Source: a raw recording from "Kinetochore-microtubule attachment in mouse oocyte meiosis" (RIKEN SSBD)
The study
The authors examine how the stability of kinetochore-microtubule attachments is regulated in time and space during meiosis I in mouse oocytes, including the roles of Aurora B/C kinase, phosphatase and bivalent stretching.

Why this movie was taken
It is one recording from a set made to follow kinetochores and chromosomes in living oocytes under Aurora B/C inhibition. The archive says AZD1152 (Aurora B/C inhibitor) was added 3 h after nuclear envelope breakdown, but the frame of addition is not recorded and the set may include untreated controls, so treatment of this oocyte is not certain. It is one of two recordings in its session, probably consecutive parts. Left: confocal maximum projection of 17 planes, 1.5 µm apart; green, mEGFP-CENP-C (kinetochores); magenta, H2B-mCherry (chromosomes). Right: transmitted light, middle plane. 150 frames, about 5.14 min apart, 0 to 766.5 min from the start of the recording; stage at the first frame unknown. Field 30 µm, 0.119 µm per pixel. Six frames are missing (black). Whole-field jumps are probably microscope re-centring. Smoothed, gamma 0.8, fixed contrast; bleaching uncorrected. Depth is lost in the projection, microtubules are not labelled, and the recording was not selected for an event.

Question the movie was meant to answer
How do the arrangement and position of kinetochores and chromosomes change over time in an oocyte from this Aurora B/C inhibitor set, and does the chromosome configuration change?

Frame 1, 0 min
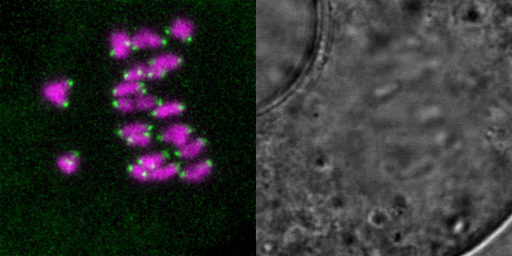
This is a mouse oocyte in meiosis I, when each chromosome is a bivalent: two homologues joined by chiasmata and sister-chromatid cohesion. Sister kinetochores work largely together, so a correctly attached bivalent has its two homologous kinetochore pairs pulled toward opposite poles. From other work, the mouse oocyte builds its spindle without centrosomes and corrects many wrong attachments. Aurora B/C phosphorylates kinetochore proteins to destabilise microtubule binding, while phosphatases oppose it, and stretching is thought to move kinetochores away from the kinase. AZD1152 should tip this balance toward stable attachments, right or wrong, though whether this oocyte has received it is unknown.

The oocyte appears to be in prometaphase I, with most bivalents already bi-oriented. They form a broad, staggered plate and lie elongated along one shared axis, many with CENP-C at opposite ends, which implies tension across the homologues. Around them, transmitted light shows a region cleared of large organelles, probably the spindle. Two bivalents sit several micrometres to one side, probably toward a pole. One turns both CENP-C signals toward the plate side; the other is compact, perhaps seen end-on. They may be incorrectly attached or not yet congressed, but without labelled microtubules their attachments cannot be read. No homologues have separated.

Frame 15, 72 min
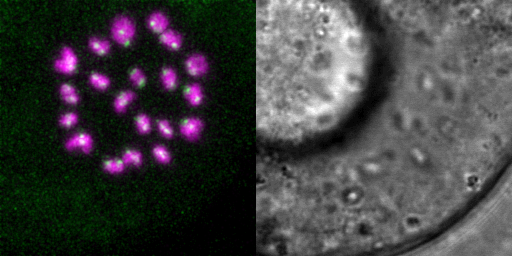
The spindle probably turned from a side view to a nearly end-on view, so we now look roughly along its axis and see the metaphase-like plate face-on. From about 26 min the bivalents opened from a staggered band into a rosette, while their paired CENP-C signals drew together in projection. By 62 min most are compact, with signals nearly superimposed, and the arrangement then changes little. Some tension loss could also shorten them, but the coordinated change favours rotation.

About 20 separate bodies can be counted, matching the mouse's 20 bivalents, so there is no sign of homologue separation. Many sit in an outer ring with smaller ones inside, perhaps because spindle microtubules push bulky chromosome arms outward.

Before the view changed much, the two outliers probably congressed. They started roughly 9–11 µm from the middle of the array and reached its near edge by 15 min, the upper one travelling about 6 µm. Neighbouring bivalents kept their projected length over these minutes, about 4.4 µm in the clearest case, so tilting alone would not have hidden that offset. Any remaining misalignment, stretch and bi-orientation are hidden once the axis points in depth.

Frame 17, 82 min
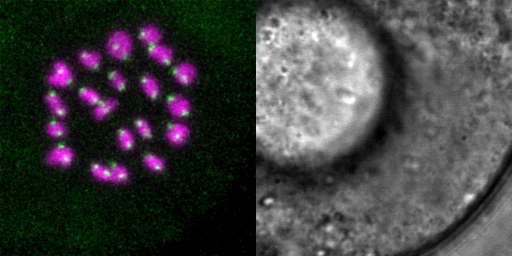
The spindle is probably tilting slightly back from the end-on view, bringing the homologous kinetochores out from above one another. Over these 10 min, CENP-C pairs that had nearly overlapped move apart to the ends of many bivalents, most clearly the inner ones. The pairs mostly open along one shared axis, while the rosette keeps its outline. That fits a small tilt, which barely alters a face-on disc but quickly exposes depth. It also supports the earlier choice of rotation over tension loss, though some added stretching cannot be excluded.

The common axis suggests that most bivalents are bi-oriented. One inner bivalent has shifted by about 1 µm relative to its neighbours and now touches another in projection. It may have moved along the spindle, or the tilt may be revealing an existing depth offset.

About 20 bodies remain, so the homologues are still joined and there is no sign of anaphase.

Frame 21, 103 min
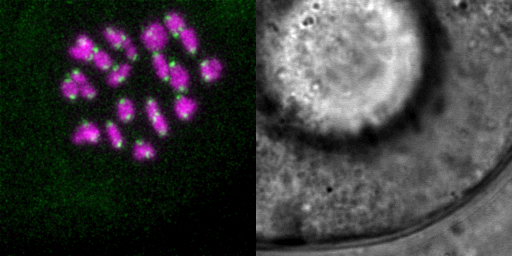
The spindle probably keeps tilting toward a side view, with the homologues of most bivalents still pulled along a common axis. From 82 to 103 min many CENP-C pairs spread further to opposite ends of their bivalents, while neighbours lying one behind another along that axis close up. Two bivalents that were well apart now meet end to end. Stretching alone would not shorten the array this way, but tilting a disc does both, so this strengthens the rotation explanation; added tension remains possible.

The change is gradual. The array also shifts within the field, which may reflect oocyte rolling or drift rather than spindle migration.

One inner bivalent is an exception: its chromatin lies across the shared axis and its CENP-C signals stay close together. It may be less stretched or held differently by its chiasmata, but its attachment cannot be read. Its contact with its neighbour has loosened, so the touch noted at 82 min was probably just overlap in depth.

About 20 bodies can still be counted, so the homologues remain joined, with no anaphase.

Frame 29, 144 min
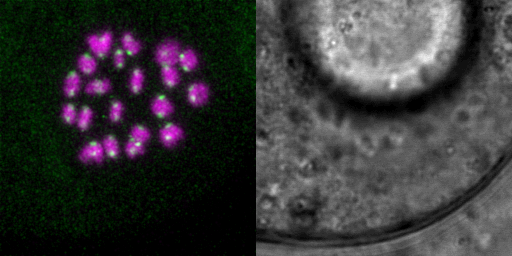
The spindle probably wobbles rather than continuing toward a side view, so the tilt described at 103 min was temporary. Until about 123 min the bivalents stay elongated and crowd together, with CENP-C at opposite ends, while their shared axis swings round by a few tens of degrees. From 129 min they open back into a rosette, and by 144 min most look shorter, with their CENP-C pairs closer together. Because spacing between bivalents widens as pairs shorten, a return toward end-on view explains this better than widespread tension loss. The turning shared axis again suggests that most bivalents are bi-oriented within one coherent spindle.

The large refractile sphere, probably an oil droplet left by microinjection, also shifts several micrometres relative to the chromosomes, so oocyte rolling or cytoplasmic movement may contribute.

The crosswise inner bivalent still lies across its neighbours' axis, so its odd orientation persists, although its attachment remains unreadable. About 20 bodies are now well resolved, so homologues remain joined, with no anaphase.

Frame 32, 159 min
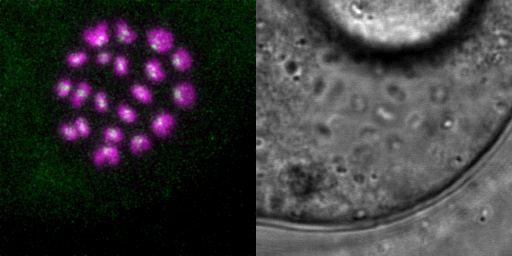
The spindle probably completes its return to a nearly end-on view, with the metaphase-like plate again lying face-on. From 144 to 159 min the CENP-C pairs of most bivalents draw together until they almost overlap, while the array opens into a rounder rosette. Transmitted light adds independent support: the single middle plane shows only a few bivalents at first but many by 159 min, spread through the organelle-poor region. The plate has therefore come closer to parallel with the imaging plane, which widespread tension loss would not explain. Bivalents that had touched or overlapped now separate, so those contacts were probably depth overlap.

The crosswise inner bivalent turns obliquely and no longer stands out. It may have reoriented, but foreshortening could also hide a persistent difference.

The ring still holds most of the bulkier bivalents, with smaller ones inside. I count 20 bodies, so homologues remain joined and anaphase has not begun. Stretch along the spindle is again hidden.

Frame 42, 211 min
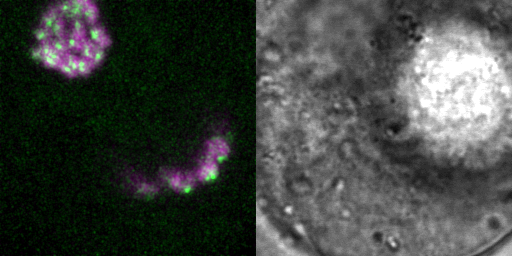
The oocyte goes through anaphase I: the homologues part between 185 and 190 min, seen end-on, so their separation shows as a change in number and size rather than as two groups moving apart. Up to 185 min the spindle tilts again, with CENP-C at both ends of many bivalents. One small body with a single CENP-C cluster then stands a few micrometres off the plate; it may be a homologue already parted or a small misaligned bivalent.

At 190 min about 30 bodies replace the 20 bivalents. Their typical projected area has halved, from about 6 to 3 µm², and most carry one CENP-C cluster instead of an opposed pair. Bivalents also vanish from the middle transmitted plane, as expected if two sets are leaving it along the depth axis. At 195 min the cortex is deeply indented beside a bulge, probably early polar body extrusion. About a dozen bodies of the same half-size remain, with the others probably out of depth.

By 206 min one set has packed into a face-on disc about 10 µm across, and by 211 min a second, edge-on mass lies about 19 µm away. CENP-C along its outer edge fits kinetochores leading poleward. Equal segregation and completed cytokinesis cannot be judged.

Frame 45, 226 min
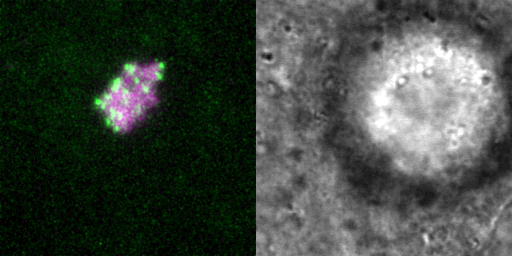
The oocyte is probably in telophase I, with the segregated homologues staying clustered as they begin the next stage. At 216 min the curved second mass still carries CENP-C on the side facing away from its partner, which strengthens the reading of poleward-led segregation. It then leaves the imaged field, so its fate and any polar body inclusion cannot be followed.

The remaining mass is probably the one seen face-on before. From 216 to 226 min its round outline narrows to about 6 by 10 µm, while many CENP-C signals collect along the edge facing away from where its partner lay. Tilting of a chromosome disc toward a side view explains both changes; some compaction may add to it.

CENP-C has also brightened: relative to H2B it is now well over twice its level before the homologues parted. H2B does not brighten in total, so the kinetochores may be gaining CENP-C, although dense packing and depth could exaggerate the rise.

At 221 min the retained mass holds roughly half the earlier H2B signal, which fits near-equal division of chromatin. The chromosomes are too crowded to count, so segregation accuracy is unreadable. Nothing yet shows decondensation or a metaphase II plate.

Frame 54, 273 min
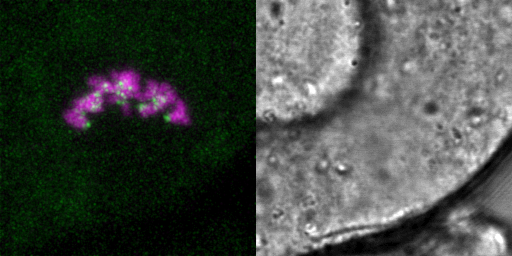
The oocyte has probably passed from telophase I through a brief interkinesis into prometaphase II: the retained chromosomes loosen instead of forming a visible nucleus. In another study, mouse oocytes reached prometaphase II, when chromosomes become individual again, about 80 min after anaphase I began (PMC6680117), close to the 70–85 min seen here. Until about 247 min they remain a compact mass with bright CENP-C mostly along the former poleward edge. By 257 min the mass opens into two connected strands, and by 273 min into a lumpy arc about 15 µm across. Tilting alone would not lengthen a 10 µm mass this much, so the chromosomes have really spread.

CENP-C dims abruptly at the same time. Between 247 and 262 min it loses about 60% of its signal while H2B stays steady, too fast and too selective for bleaching. The kinetochores probably shed CENP-C gained after anaphase, with unpacking adding to the effect. The smaller spots lie largely toward the concave side, which faces the cortex. Kinetochores have probably let go of the old pole and are turning toward microtubules in the organelle-poor zone there, perhaps a spindle remnant or a forming meiosis II spindle; rotation of the whole group may contribute.

No metaphase II plate has formed, and polar body completion remains unseen.

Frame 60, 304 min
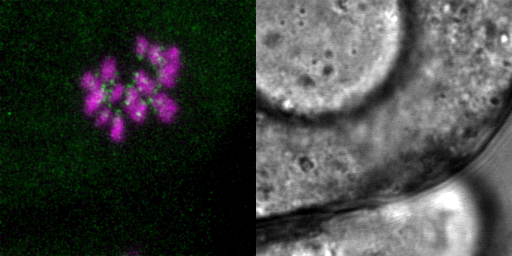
The retained chromosomes are probably in prometaphase II, gathering around a forming meiosis II spindle. The arc curls into a horseshoe by 278 min and closes into a ring about 12–14 µm across by 283 min. CENP-C sits mainly at the inner ends, with chromatin pointing outward. Mouse centromeres lie near one chromosome end, so microtubules inside the ring probably hold the kinetochores while pushing the arms outward. This supports the earlier reading that kinetochores turned toward a new microtubule array. The ring is notable because tracking of other mouse oocytes found no equatorial ring in prometaphase II (PMC6680117); here it is brief. From 288 min some chromosomes lie inside it, and by 304 min its opening has largely filled; they may be moving across the spindle, or it may be tilting. There is no clear plate, and crowding prevents a secure count.

A second, lumpy CENP-C-bearing mass reappears within a separate cell body from 278 to 298 min, then leaves view. A boundary between the two suggests that the first polar body has been cut off, although the body's large size leaves a neighbouring oocyte possible. Completed cytokinesis and equal segregation remain unproven.

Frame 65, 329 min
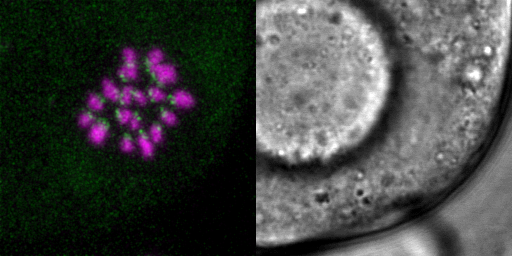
The retained chromosomes are probably settling into a face-on prometaphase II plate, with microtubules spacing them apart across a spindle seen nearly end-on. The crowded clumps of 304 min loosen gradually, and by 329 min they form a rounded rosette about 13–14 µm across, with many outer chromosomes around a smaller inner group. On many outer chromosomes CENP-C still faces inward and the bulk of the chromatin faces out, so the arrangement described in the closing ring persists. The smaller CENP-C spots cannot be paired reliably, so bi-orientation is unreadable, and chromosomes offset along the depth axis would look aligned.

I count about 18 bodies. With some overlap, this fits the 20 dyads expected after equal segregation, but does not establish it.

Between 309 and 324 min, small separate chromatin bodies, at least one with CENP-C, appear in the adjoining cell body and then leave view. If that is the polar body, its chromosomes have probably scattered while staying condensed.

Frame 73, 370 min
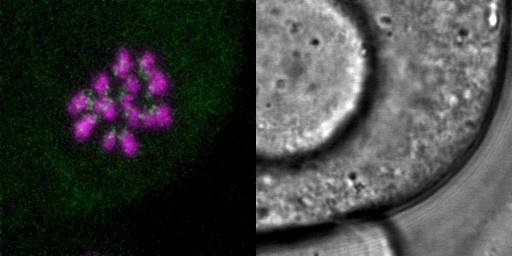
The retained chromosomes are probably still in prometaphase II, held in the same face-on rosette while the spindle wobbles and individual chromosomes shift within it. The array stays about 12–14 µm across, and many outer chromosomes keep CENP-C facing inward with chromatin outward, so the forces spacing them appear sustained.

By 350 min the outline becomes oblong and a gap opens among the inner chromosomes. By 370 min the outline is rounder again, with neighbours regrouped. A temporary tilt explains the shape change, but the uneven regrouping suggests some chromosomes also moved relative to one another, either across the spindle or along its hidden axis. CENP-C spots separate most clearly around 345–350 min, yet still cannot be paired, so bi-orientation remains unreadable.

Only about 15 bodies resolve now; overlap probably accounts for the drop from 18. Chromatin in the adjoining cell body reappears briefly at the field edge, still compact. There is no sign of anaphase II.

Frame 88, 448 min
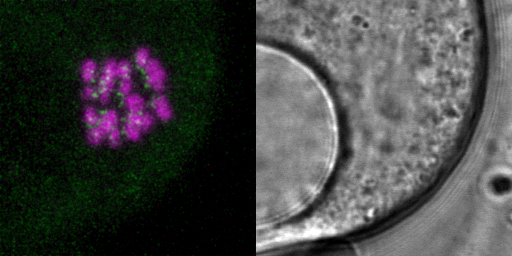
The retained chromosomes probably remain in the meiosis II spindle as a slowly shifting, nearly face-on array, with no sign of anaphase II. From other work, mouse eggs pause at metaphase II because cytostatic factor restrains the APC/C, so continued condensation without separation would fit, but arrest cannot be told from unfinished congression here.

The chromosomes regroup gradually: an inner opening is clearest around 422–437 min, then partly fills, and a small group projecting on the side away from the nearby cortex is drawn in by 432 min. By 448 min the array is slightly tighter, about 11–12 µm across, and squarer, with a cleft remaining on its cortical side. Chromosomes have probably moved within the spindle, although a modest tilt could also bring them closer in projection. The oil droplet and cortex also shift by 448 min, so oocyte rolling may contribute.

CENP-C spots now overlie many chromosomes, weakening the earlier inward-facing pattern, but sister pairs remain unreadable. Chromatin in the direction of the adjoining cell body reappears at the field edge several times between 376 and 432 min, still condensed and with CENP-C in some frames.

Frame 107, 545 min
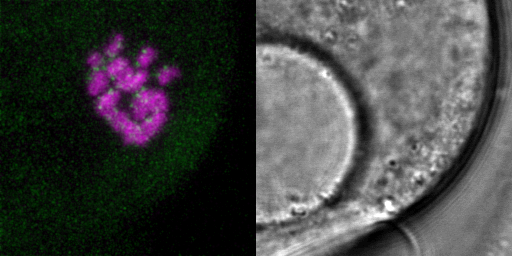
The retained chromosomes are probably still in meiosis II, in a spindle that turns toward a side view and then back. From 448 to 514 min the array narrows gradually, and by 530 min it is a band about 11–12 µm long and 5 µm thick, as expected of a plate seen nearly edge-on. This view finally supports a real, though thick and uneven, plate, which the face-on rosettes could not establish. One CENP-C-bearing chromosome or small group projects several micrometres from the band near one end, so alignment is probably incomplete.

By 545 min the chromosomes reopen into a ring, with several separate bodies on the side away from the nearby cortex. Rotation back probably explains much of this rapid widening, but the lopsided scatter suggests that some chromosomes have also left the plate or were never aligned.

The chromosomes do not split into two receding groups, so there is no sign of anaphase II. Sister attachments remain unreadable. Condensed chromatin briefly reappears at the field edge, in the direction of the adjoining cell body, around 494–514 min.

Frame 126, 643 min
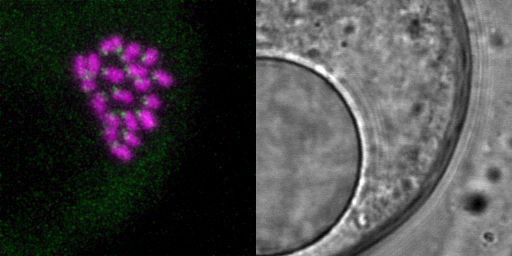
The retained chromosomes are probably held as a face-on meiosis II array, condensed and evenly spaced by spindle microtubules. By 576 min the crowded ring has opened into separate bodies, and this wedge, about 11 by 15 µm, then largely persists. The bodies that seemed scattered at 545 min now form part of it, so my suggestion that they had left the plate looks weaker. A changed focus, seen at the oil droplet's rim, probably adds to the clarity.

I count about 20 bodies at 643 min, which supports equal segregation of 20 dyads but cannot exclude overlap or single chromatids. CENP-C spots sit on or beside most bodies, but sister attachments remain unreadable.

One corner chromosome projects outward at 612–628 min and lies beside its neighbours again by 643 min, so individual chromosomes still move. The array tapers where droplet and cortex converge, perhaps because the droplet confines the spindle. No anaphase II is visible.

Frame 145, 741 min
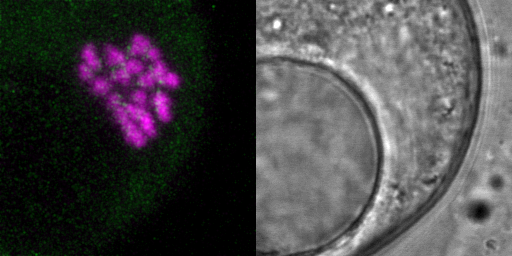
The retained chromosomes are probably still held in a meiosis II spindle seen nearly face-on. Their wedge shape and about 19–20 bodies persist until at least 689 min, and repeated similar counts make loss or gain of whole chromosomes during this interval unlikely.

Between 710 and 741 min neighbours crowd together, especially at the narrow end, where the tip chromosome stands apart at 725 min and then merges into a clump. The array shortens only slightly, to about 13 µm. A modest tilt probably explains much of this, with local chromosome movement adding to it. CENP-C spots also become less distinct; the droplet's rim defocuses over the same frames, so a depth shift is likelier than kinetochore loss, though bleaching may contribute.

The chromosomes have neither split into two groups nor decondensed roughly nine hours after the probable anaphase I. This favours metaphase II arrest over merely slow congression, but with attachments unreadable, persistent misalignment cannot be excluded.

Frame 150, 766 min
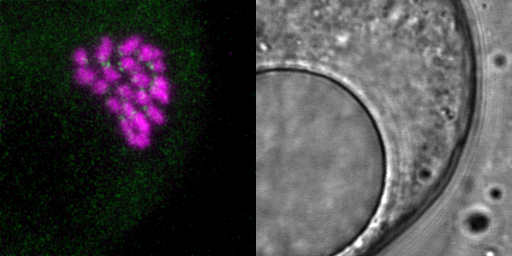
The retained chromosomes probably stay in a face-on meiosis II spindle to the end of the recording, with individual chromosomes still moving within a stable array. The crowding of 741 min loosens by 756 min, and about 20 condensed bodies persist in a wedge 13–14 µm long. The tip chromosome stands apart at 746–751 min, then lies against its neighbours from 756 min and is part of a clump by 766 min. Having come and gone before, this looks like local fluctuation, or an offset exposed by wobble, rather than progressive loss of alignment.

CENP-C spots become distinct again between several chromosomes as the droplet's rim sharpens, which supports a depth shift over kinetochore loss at 741 min. Sister pairs still cannot be read.

With neither anaphase II nor decondensation, metaphase II arrest remains the likeliest state. Overall, the oocyte probably progressed from bi-oriented bivalents through anaphase I to this array; Aurora B/C inhibition cannot be inferred without knowing its treatment.

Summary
In meiosis I, microtubules pull homologous kinetochores toward opposite poles while chiasmata and cohesion hold the bivalents together, creating tension. Aurora B/C destabilises attachments and phosphatases oppose it. At 0 min most bivalents probably were bi-oriented, lying along a shared axis with CENP-C at opposite ends, while two lay off the plate; these reached the array by 15 min, probably by congression. Until 180 min about 20 bodies persisted; their changing lengths and spacing mostly fit a spindle tilting between side and end-on views.

Homologues separated between 185 and 190 min, seen end-on: about 30 bodies of half the area, mostly with one CENP-C cluster each, replaced the bivalents. A cortical bulge followed at 195 min and two distant masses by 211 min. The retained mass stayed compact until 247 min, opened into an arc by 273 min and closed into a ring by 283 min, probably around a forming meiosis II spindle. It became a rosette by 329 min, looked like a thick plate edge-on at 530 min, and ended as a wedge of about 20 bodies. Without anaphase II or decondensation by 766 min, metaphase II arrest is likeliest.

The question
The movie answers partly. Chromosome configuration clearly changes: a bivalent plate (0 min) and rosette (144 min) give way to separated homologues (190 min), two masses (211 min), an arc (273 min), a ring (283 min) and a long-lasting meiosis II array (448–766 min). CENP-C shows paired ends on bivalents, then signal along the outer, probably poleward, edge of a separated mass (211–216 min), then mainly inward-facing spots in the ring (283–304 min).

Rotation and lost depth obscure stretch and alignment, and unlabelled microtubules leave attachments unreadable. A steady count near 20 in late meiosis II supports equal segregation but does not prove it. Treatment and its timing are unknown. Strong Aurora B/C inhibition in other work leaves chromosomes misaligned and makes oocytes retract the polar body (PMC3937256). The second recording of this set, L17, looks like that, with scattered bivalents, a bulge that regresses and chromosome sets that come back together. This oocyte does not, so it looks untreated or little affected, but no change can be assigned to the drug.

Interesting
First, the retained chromosomes spread into an arc and closed into a ring within about 30 min (257–283 min), with CENP-C mainly inward, although tracking elsewhere found no ring in mouse prometaphase II (PMC6680117). A new microtubule array may gather kinetochores while pushing arms outward. I am confident of the shape change, moderately of the cause. Imaging labelled tubulin in 3D, with and without brief nocodazole treatment, would test it.

Second, CENP-C relative to H2B more than doubled after anaphase I (185–221 min), then lost about 60% within 15 min as the chromosomes became individual again (247–262 min), while H2B stayed steady during the loss. L17 shows a smaller rise and a slower fall. Kinetochores may gain CENP-C when Cdk1 activity is low and shed it on entering meiosis II. I am confident of the signal change, moderately of real loading, since packing and depth could contribute. Summed 3D intensities, photobleaching recovery and brief Cdk1 inhibition would test it.

Third, bulkier bivalents tended to occupy the rim of the meiosis I rosette, with smaller ones inside (about 4.4 against 3.6 µm² in projection at 72 min; a similar tendency at 159–170 min). Chromosome size may set position through outward forces on arms. Confidence is low to moderate, since the trend is weak and projection affects apparent size. Chromosome-specific labels and reduced chromokinesin Kid (KIF22) activity would test this.

